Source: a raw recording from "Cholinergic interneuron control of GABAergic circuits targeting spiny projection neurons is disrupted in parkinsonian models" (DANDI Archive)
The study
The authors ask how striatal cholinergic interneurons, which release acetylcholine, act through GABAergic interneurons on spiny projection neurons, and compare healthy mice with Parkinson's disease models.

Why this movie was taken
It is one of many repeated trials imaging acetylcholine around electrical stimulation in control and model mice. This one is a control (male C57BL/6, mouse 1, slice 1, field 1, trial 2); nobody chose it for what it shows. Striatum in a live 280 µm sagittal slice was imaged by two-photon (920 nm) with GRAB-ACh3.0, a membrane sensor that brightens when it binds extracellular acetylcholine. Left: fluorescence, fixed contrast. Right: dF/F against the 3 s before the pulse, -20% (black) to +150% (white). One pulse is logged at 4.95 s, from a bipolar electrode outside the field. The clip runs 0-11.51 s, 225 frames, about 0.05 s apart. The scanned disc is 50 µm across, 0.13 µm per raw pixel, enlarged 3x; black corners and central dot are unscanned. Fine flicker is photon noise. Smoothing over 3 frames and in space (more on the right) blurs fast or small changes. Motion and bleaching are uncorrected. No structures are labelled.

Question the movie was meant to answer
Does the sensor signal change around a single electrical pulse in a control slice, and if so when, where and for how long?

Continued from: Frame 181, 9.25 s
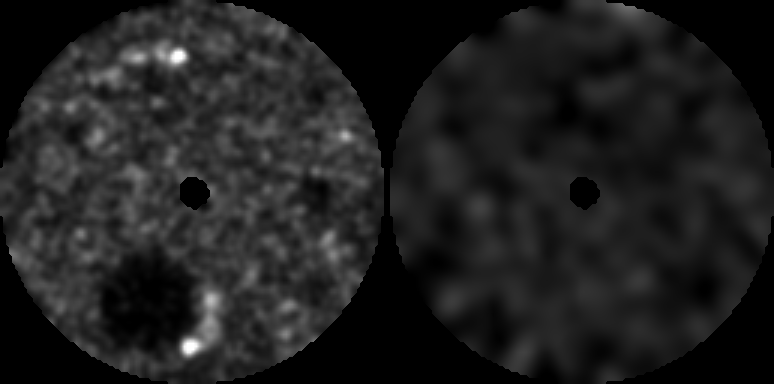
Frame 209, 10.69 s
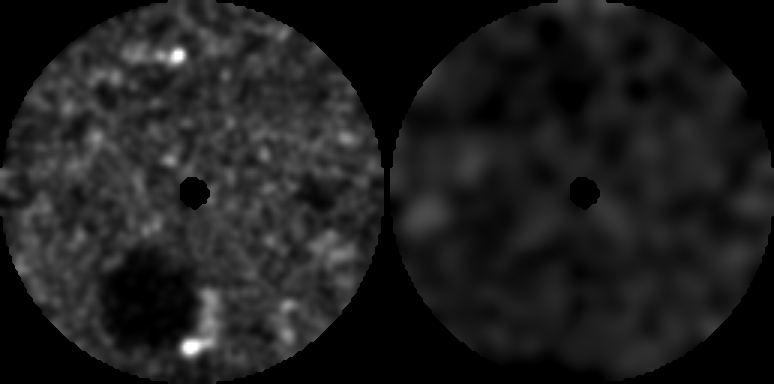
The neuropil remains at rest from about 4.3 to 5.7 s after the logged pulse, with no new acetylcholine release resolved. Slightly raised and lowered patches still come and go, including a low one above the putative cell body at 10.23 s that is gone by 10.43 s. The raised patch near the rim at 10.69 s emerges only over the last two frames and is no stronger than resting flicker, so it is not evidence of local release.

The sensor still averages about 2% below baseline, without clear recovery, which continues to favour slow bleaching over a pause in cholinergic firing. The fainter end of the upper bright process dims again at 10.69 s, as at 7.81 s. Repetition at the same site makes a small focus shift somewhat more likely than noise alone, while the putative cell body holds its place.

Extracellular quiet does not mean that the receiving cells have reset. In other work, muscarinic signalling in spiny projection neurons can last for seconds through G proteins, which this sensor cannot report.

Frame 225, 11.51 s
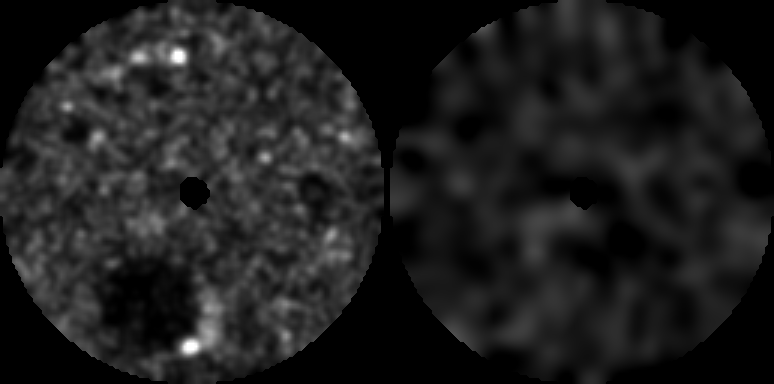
The neuropil ends the recording at rest, about 6.6 s after the logged pulse, with no further acetylcholine release resolved. The sensor ends about 3% below baseline, and the sharper patchiness at 11.51 s, including a raised patch between the putative cell body and the unscanned centre, probably reflects less averaging at the clip's last frame. The fainter end of the upper bright process is back by 10.84 s, so its dimming was brief, and noise is again as likely as the focus shift favoured at 10.69 s.

In this trial, one pulse was followed by a single acetylcholine transient across nearly all responsive neuropil, peaking within about 0.1 s, falling to half its peak by roughly 0.3 s and largely gone by 0.9 s. Synchronous release from many cholinergic axons, ended by hydrolysis, explains it best. Whether the axons were driven directly or through other inputs, and whether the GABAergic interneurons responded, cannot be seen here.

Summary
Striatal cholinergic interneurons supply this neuropil through dense axons, and acetylcholinesterase rapidly hydrolyses what they release. GRAB-ACh3.0 reports acetylcholine reaching the outside of nearby membranes. From 0 to 4.83 s, no release rose above photon noise, although a steady tone would be hidden in the baseline; the field only dimmed by about 10%, mostly in the first second, as other control fields did. Around the logged pulse, the sensor brightened in the central neuropil (4.88 s) and then almost everywhere (4.98 s), with a field average near 70% dF/F at 5.04 s, 80% in the outer neuropil and above 100% in places. Many axons probably released together. Whether the electrode drove them directly or through other inputs is unknown.

Dimming began by 5.09 s and was field-wide at 5.14 s, with a time constant near 0.3 s. The signal fell to about two-fifths of peak by 5.29 s and 5-10% dF/F by 5.86 s, and was within resting flicker by 6.37 s. This fits hydrolysis plus sensor unbinding, which cannot be separated here. No second release was resolved through 11.51 s. The final level, 2-3% below baseline, probably reflects bleaching: a control field that barely responded sank equally.

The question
Yes, clearly for this trial. The sensor rose around the pulse (4.88-4.98 s), peaked within about 0.1 s of it, fell to half by roughly 0.3 s (about 5.25 s) and was largely gone by 0.9 s (5.86 s). It rose across nearly all neuropil; the putative cell body, the bright process beside it and a few patches responded weakly.

The first rise is labelled 0.07 s before the pulse, but smoothing that borrows a quarter of the next frame accounts for it. With smoothing undone, tissue within about 15 µm of the centre jumps in the frame containing the pulse and the rest one frame later, as an inward spiral scan would give. Three other control fields show this too, so the central bias does not map release sites. Onset is resolved only to about a frame. Sensor unbinding may make acetylcholine itself seem longer-lived.

The response recurred in those three control fields, but a fourth, from another slice of this mouse, rose only about 4%, so its size is not uniform. Without a no-pulse or drug control, causation is strongly suggested rather than proved.

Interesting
1. The bright process beside the putative cell body barely brightened (about 4%), in absolute terms as well as dF/F, so its brightness is not responsive surface sensor. It may hold autofluorescence or intracellular sensor. The upper bright process is mixed: its middle gained about as much as the neuropil, its tip proportionally little. Weak response is fairly sure; cause unknown. Test with sensor-negative tissue, a binding-dead sensor and saturating acetylcholine.

2. Acetylcholine rose almost everywhere, but not evenly: the same sites stayed stronger through peak and decay, more consistently than noise allows. Two spots at the rim near the cell body exceeded 100% and faded more slowly (about 0.4 s). Uneven responsive membrane, release or clearance, or edge effects, could explain this. Dense varicosities fit the broad rise, but it does not prove long-range volume transmission, which a striatal model disputes (PMC8878708). Test with faster, less-smoothed imaging, labelled cholinergic axons, weaker stimulation and an acetylcholinesterase inhibitor, which lengthened evoked signals in other slices (PMC13449880).

3. No clear dip or rebound followed the transient. Resting tone may be low, or any pause, often only 200-300 ms in other work (PMC9142149), may be masked by slow unbinding. Confidence that this reflects physiology is low. Test by recording cholinergic interneurons during imaging, averaging bleach-corrected trials and measuring tone with a muscarinic antagonist that blocks the sensor. Paired pulses would reveal terminal depression.

